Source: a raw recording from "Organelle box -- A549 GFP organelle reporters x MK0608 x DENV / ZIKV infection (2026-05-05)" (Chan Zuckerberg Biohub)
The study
Live human lung adenocarcinoma A549 cells, each well carrying one GFP organelle marker and one mCherry virus reporter, are filmed with or without dengue or Zika virus, and with the antiviral MK-0608 (blocks viral genome replication) or its solvent DMSO.

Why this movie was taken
It is one of 16 fields of well D2, uninfected with DMSO, a vehicle control; well D3 is uninfected with 30 µM MK-0608. Nobody chose it for what it shows. Top left: GFP-G3BP1, a stress-granule marker (maximum projection, perhaps not the cells' whole depth). Top right: label-free phase, one plane. Bottom left: mCherry pAL40, a DENV infection sensor; from general knowledge, such sensors are anchored in the endoplasmic reticulum and enter the nucleus once cut by the viral protease. Bottom right: merge, GFP green, mCherry magenta. Spinning-disk confocal, 0.353 µm per pixel; 4 frames at 0, 6, 12 and 18 h after the first. Cells can move, divide or detach unseen between frames. Contrast is fixed, gamma 0.7; the brightest parts can saturate. Bleaching, drift and focus are uncorrected. Fields of one well may overlap and are not independent replicates.

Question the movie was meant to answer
Without virus or antiviral, how are G3BP1 and the sensor distributed in the cells, and does either distribution, or the cells themselves, change over 18 h?

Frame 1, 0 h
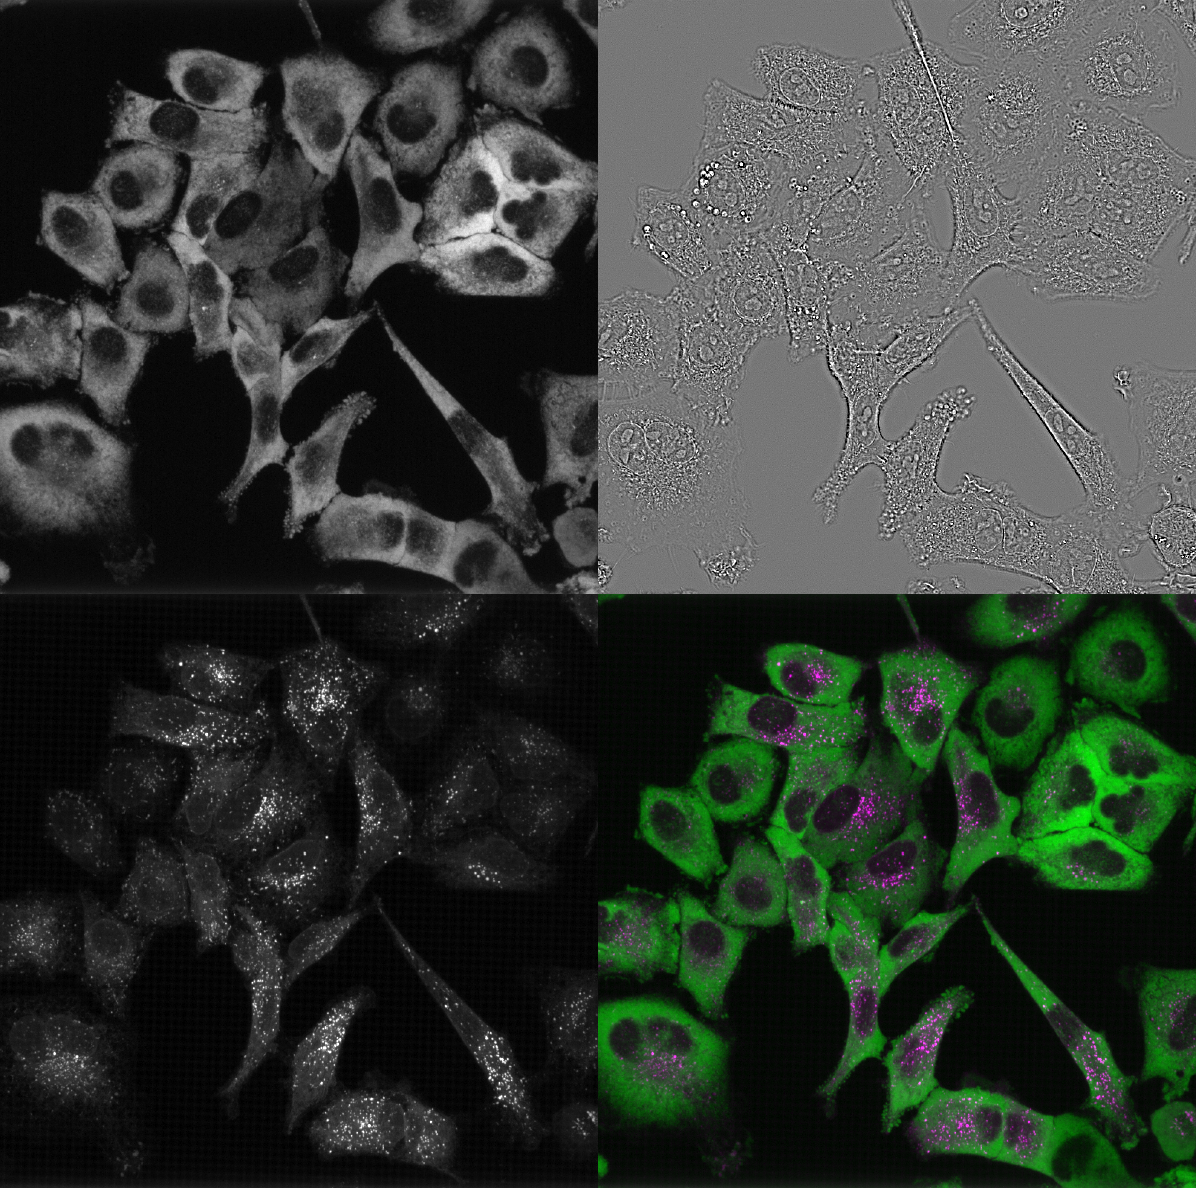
These A549 cells are an unstressed, uninfected baseline for two readouts. G3BP1 is an RNA-binding protein that normally stays dispersed in the cytosol; when translation initiation stalls, it condenses with untranslated mRNA and stalled initiation complexes into stress granules. The sensor should remain tethered to the endoplasmic reticulum unless a dengue protease cuts it and frees mCherry to enter the nucleus. With only DMSO present, the test is whether either readout shifts on its own over 18 h.

At the start, G3BP1 fills the cytoplasm almost evenly and is largely excluded from nuclei. Isolated small bright specks appear, but no fields of granules, so most cells are probably translating normally. The sensor gives a faint haze plus many bright puncta, often clustered beside the nucleus. Fine rims around many nuclei fit sensor in the nuclear envelope, which is continuous with the endoplasmic reticulum; nuclear haze only matches the cytoplasm between puncta, so nothing suggests cleavage. G3BP1 does not rise at the puncta, so they are not stress granules; they are probably mCherry accumulating in lysosomes, whose proteases related red proteins resist (PMC9385206), though aggregates are possible.

Levels of both markers differ between neighbours, and one G3BP1-positive cell near the lower edge has almost no sensor, probably reflecting unequal expression. The cells form a loose island with open space to spread into, some polygonal, one a long spindle, several with lobed nuclei, and a large one with at least two nuclei. At the right edge a rounded cell has smooth G3BP1 without a clear nuclear void, probably in mitosis, so the population seems to be cycling already.

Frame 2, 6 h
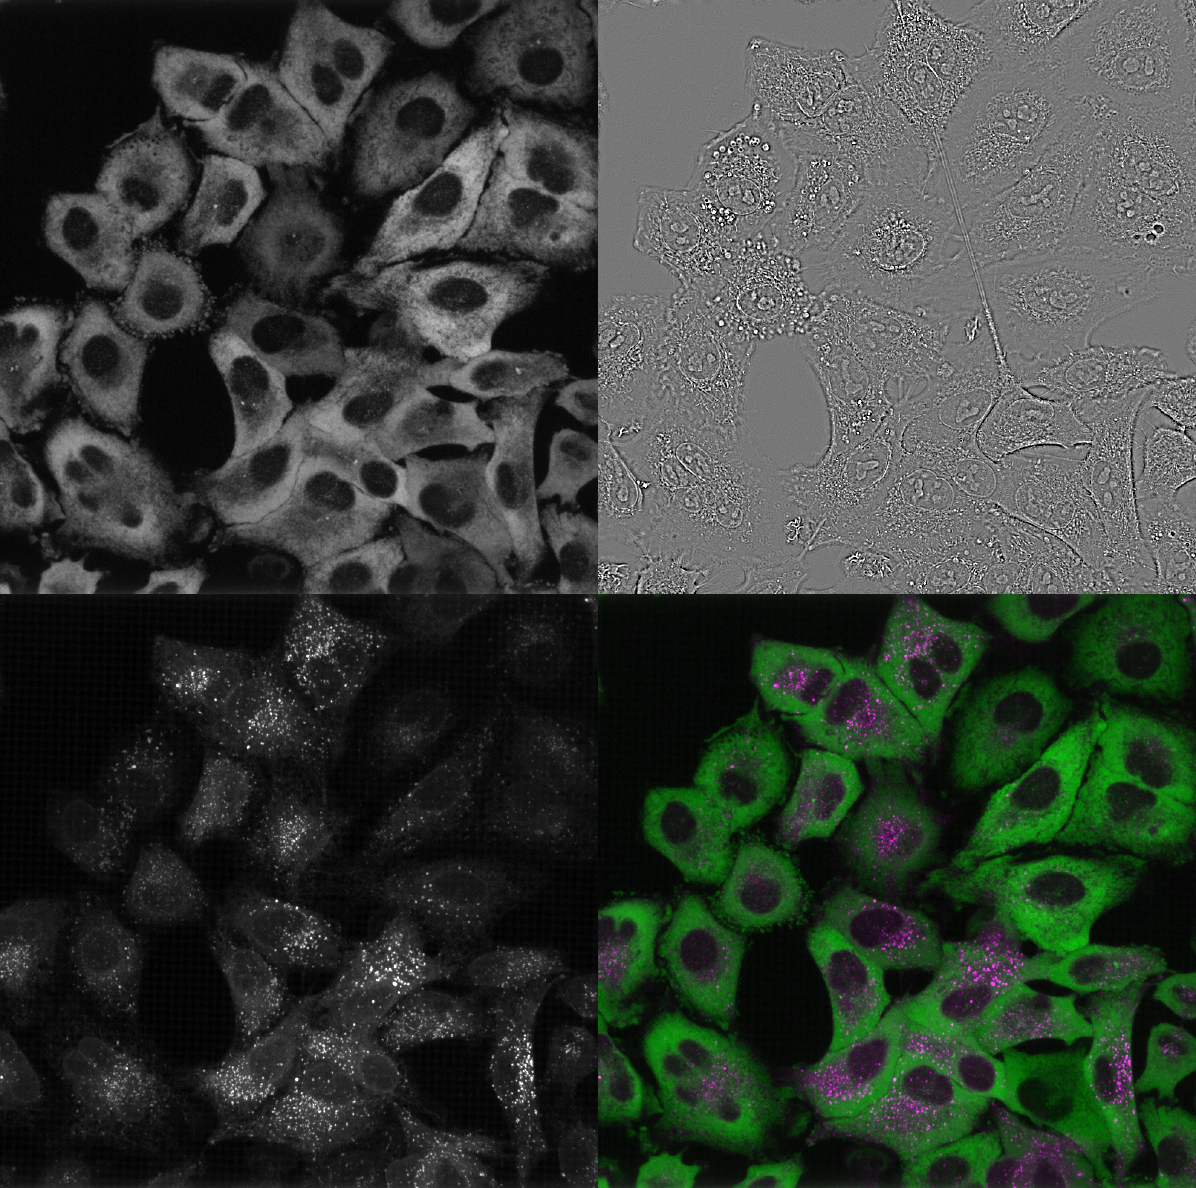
The island is filling in as cells crawl and spread, while both readouts hold at baseline. Cells have raised their cover from about 55 to about 70% of the field and occupy most of the open ground that lay below the island, meeting along close borders. The long spindle has lost its shape; it may be the elongated, punctum-rich cell now lying near its place. Migration, spreading and division could all contribute, but six hours between frames hides their shares. The bright G3BP1 group at the right margin has dimmed and widened. Its brightest signal falls by about a quarter while cells elsewhere lose about a tenth, so bleaching shared by all cells cannot explain it alone; flatter cells probably put less cytoplasm in the light path.

G3BP1 remains diffuse and outside nuclei, with only isolated specks, so neither this rearrangement nor DMSO triggers widespread stress-granule assembly. Sensor puncta still gather near nuclei, whose haze does not exceed that of the cytoplasm in most cells, giving no sign of cleavage.

Two left-side cells carry refractile beads of different kinds. In one, beads near the edge coincide with small G3BP1-free holes, fitting lipid droplets or vacuoles. Its lower neighbour has become ringed by beads, and G3BP1-containing dots fringe its edge, fitting cytosol-filled blebs or small protrusions. The large cell at the left edge, if the same one, now shows four nuclear profiles, one lying well apart from the rest across G3BP1-containing cytoplasm, so it is probably multinucleate.

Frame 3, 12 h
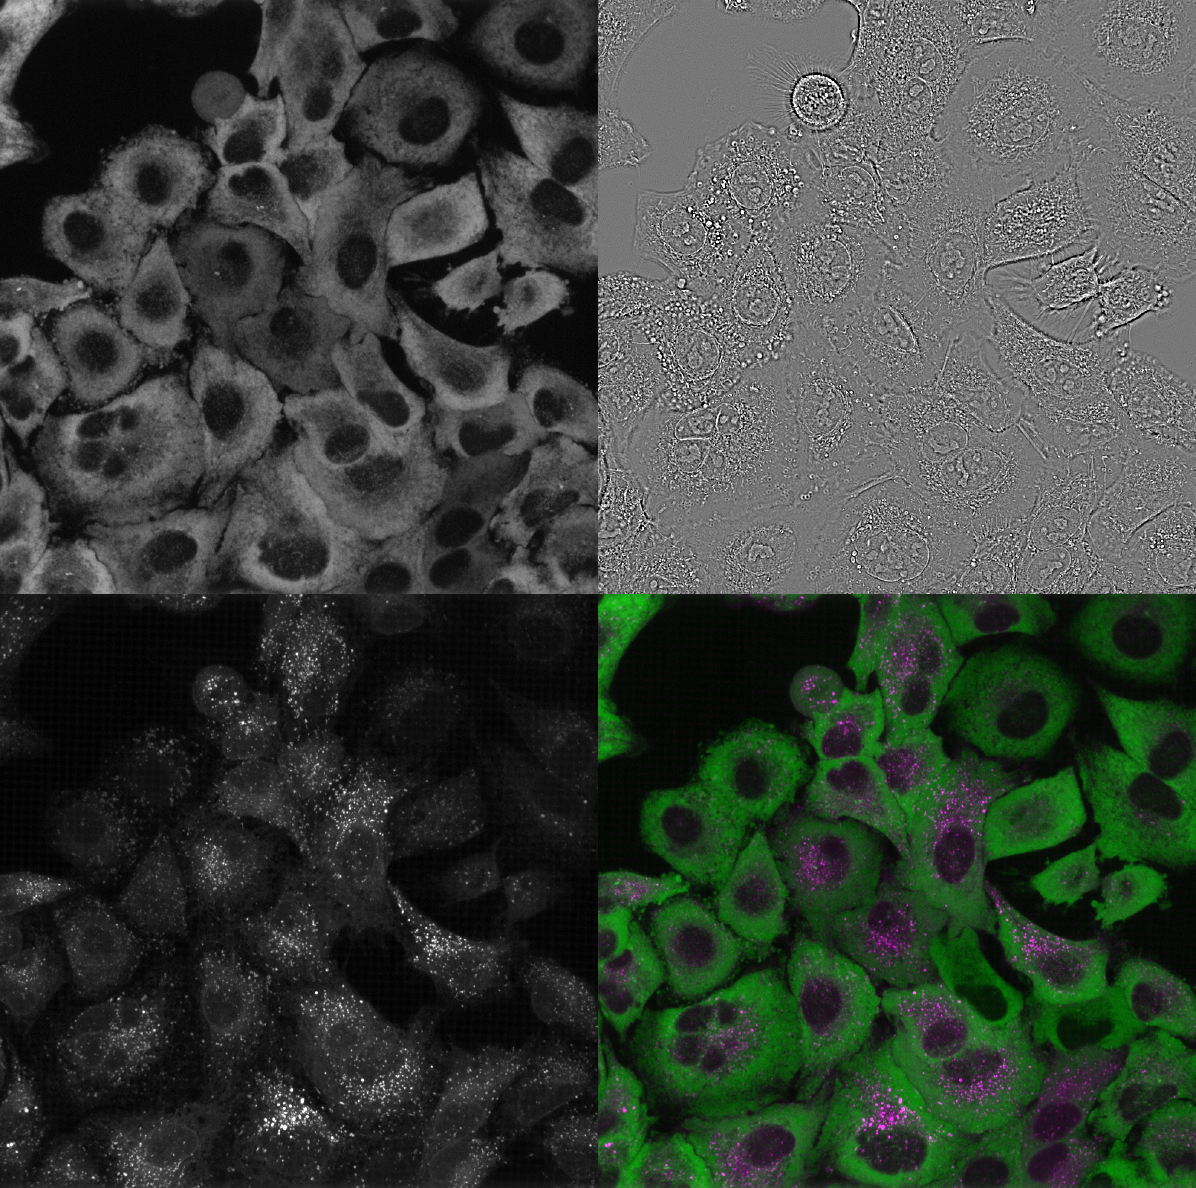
Cells in this vehicle-treated population are probably passing through mitosis while the sheet keeps rearranging. At the upper gap, one cell has rounded up and stays attached by radiating retraction fibres; G3BP1 fills it almost evenly with no clear nuclear void, as expected after nuclear envelope breakdown. Its smooth outline, without blebs, favours mitosis over death, though chromosomes are unlabelled. On the right, two small, ruffled cells face each other across a narrow junction, with G3BP1 only weakly excluded from their centres. They are probably new daughters respreading, but the division itself fell between frames. A compact cell just above them also has a blurred, partly filled nuclear void; it may be thickening or rounding before division.

Neighbours have closed the central gap, and the long phase-visible process that crossed cells at 6 h has retracted or broken. The large left-hand cell still has about four nuclear profiles, now gathered closer together, so they can shift relative to one another, as separate nuclei would.

G3BP1 still forms no widespread granules, including in the rounded cell, which also keeps its sensor as puncta. In most interphase cells, nuclear sensor haze stays at or below that of the surrounding cytoplasm, so there is no sign of cleavage.

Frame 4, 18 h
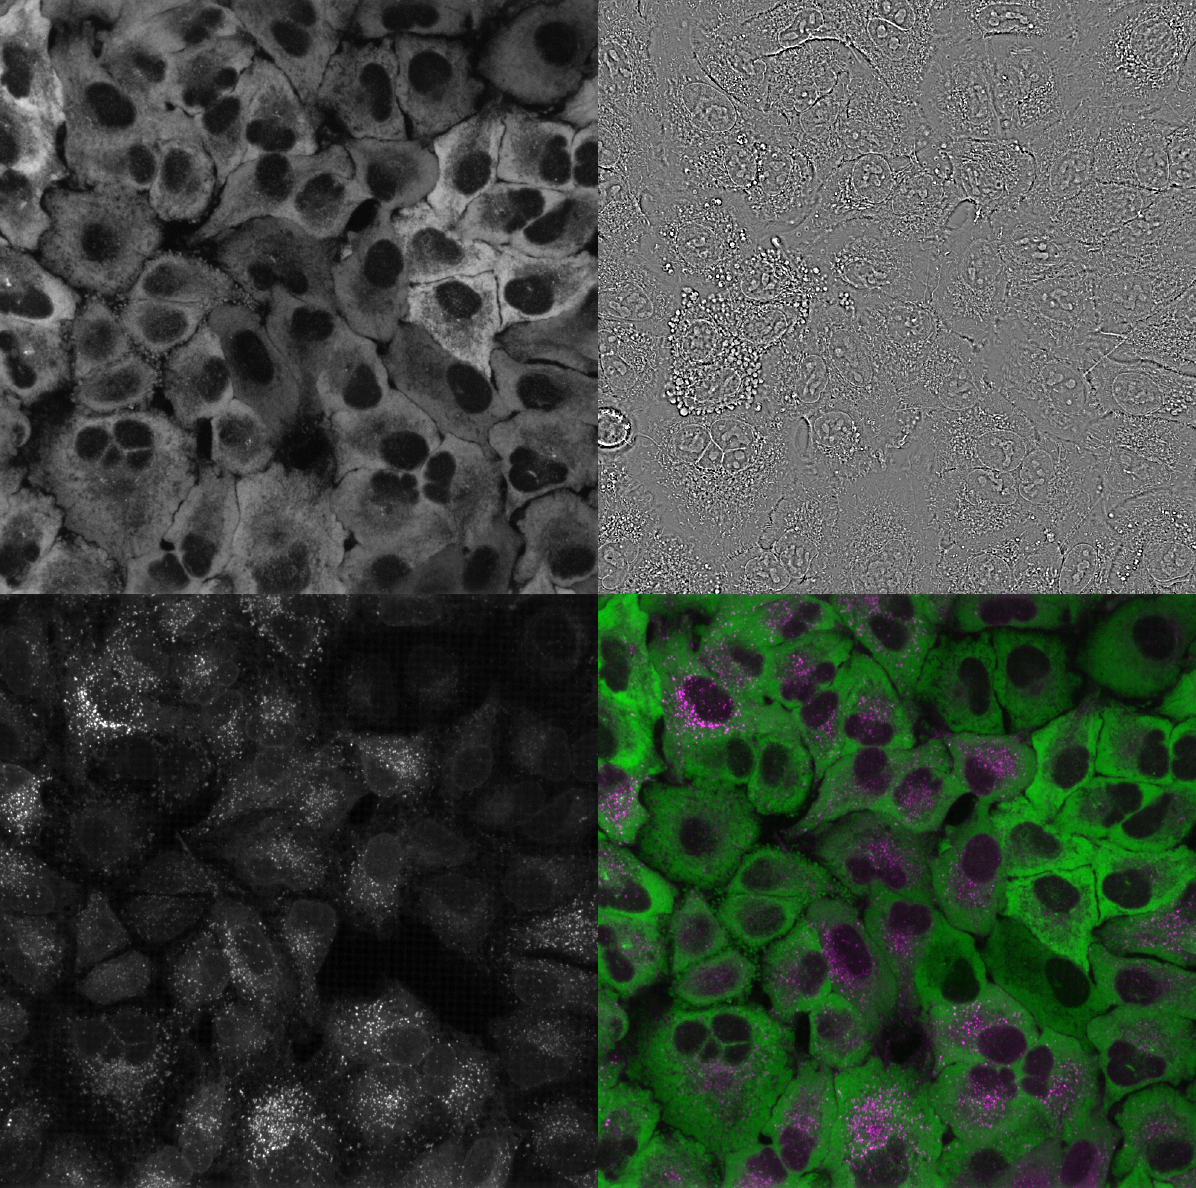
The A549 population has grown into a nearly continuous sheet without switching either readout, and division has probably helped. On the left, two beaded cells have given way to four smaller beaded ones, arranged as two pairs with shared straight borders; the upper pair has the weaker sensor signal, as the upper cell did at 12 h. Both cells therefore probably divided, unseen. On the right, at least four closely bordered cells with bright G3BP1 now lie where the ruffled pair and the compact cell were, fitting respread daughters. Their G3BP1 is again brighter, so the dimming was not a one-way loss; smaller, thicker cells would explain it, though expression could differ.

Cells have closed the upper gap and most of the right-hand one, leaving only slits, with migration and spreading also contributing. The round cell at the upper gap is no longer identifiable, so its presumed mitosis remains unconfirmed. Another rounded cell at the left edge keeps a G3BP1-poor, nucleus-like hollow, so it may be detaching or only beginning to round rather than in full mitosis.

The large cell holds four nuclear profiles pressed together, divided by thin strips of G3BP1-containing cytoplasm; it has not visibly divided. Bright refractile beads on the left-hand group have roughly doubled, and G3BP1-containing dots still fringe these cells.

G3BP1 remains diffuse apart from isolated specks. Sensor puncta persist, and the faint haze in some nuclei is no stronger than at 0 h, so none accumulates mCherry strongly.

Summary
Uninfected A549 cells keep G3BP1 dispersed in the cytosol while translation proceeds, and the sensor should stay outside the nucleus unless a viral protease cuts it; a comparable tethered reporter moved into nuclei from about 8 h of dengue infection (PMC9640912). Both patterns held here. At 0 h the cells formed a loose island, with diffuse G3BP1 largely excluded from nuclei, sensor puncta often clustered nearby, and one rounded, probably mitotic cell. By 6 h the cells had occupied much of the open ground without widespread stress-granule formation. At 12 h one cell had rounded up on retraction fibres, its G3BP1 without a clear nuclear void, probably in mitosis, and two small, ruffled cells were probably respreading daughters. By 18 h two beaded cells had been replaced by four smaller ones in pairs, probably two more divisions, although no division was captured. Cell cover rose from about 55 to 90% of the field, and cell number rose from roughly 30 to nearly 60 by eye. Migration, spreading and probably division closed the gaps, in unknown proportions. The large left-hand cell kept about four nuclear profiles from 6 to 18 h.

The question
Largely answered for this field. In all four frames G3BP1 is diffuse and mostly cytoplasmic, with isolated specks but no widespread granules; artificial granules twice as bright as the cytoplasm would mostly have been detected. The sensor remains a faint haze with puncta and, in many cells, a nuclear rim. Nuclear haze is about 0.8 to 0.95 of the cytoplasmic haze between puncta at every time, exceeds it in a few cells, and does not rise strongly. The cells do change, from a loose island to a near-confluent sheet, as they do in two other fields of this well. Granules that come and go within six hours would be missed. G3BP1 dims and re-brightens in the right-hand group as cells flatten and then pack, so small intensity shifts do not report expression. Without untreated, infected or stressed comparison cells, DMSO's effect cannot be isolated, nor can either reporter be shown to respond.

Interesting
1. Some G3BP1-positive cells have almost no sensor, in every frame. They may have silenced or never received it, so infection in them could go unreported. I am fairly sure of the difference, not its cause. Antibody staining for viral protein after infection would reveal missed cells; sorting and regrowing sensor-low cells would test silencing.

2. The large cell's four nuclear profiles lie apart at 6 h and press together by 18 h, so they are probably separate nuclei; lobed nuclei in other cells are present from 0 h and in other fields. Failed cytokinesis, cell fusion or nuclear deformation could produce them. I am confident of the shapes, not their origin. DNA and lamin staining in three dimensions would separate lobes from nuclei; imaging every few minutes would test origin.

3. Bright refractile beads on a left-hand group of cells roughly double by 18 h, as two beaded cells become two beaded pairs. Some coincide with G3BP1-free holes, others with G3BP1-containing dots, so droplets or vacuoles may mix with blebs. A similar beaded group appears in an MK-0608 field, so it is not peculiar to this well; an inherited state or local stress could explain it. I am fairly sure they increase and unsure what they are. Membrane and lipid dyes, annexin V and lineage tracking would help.

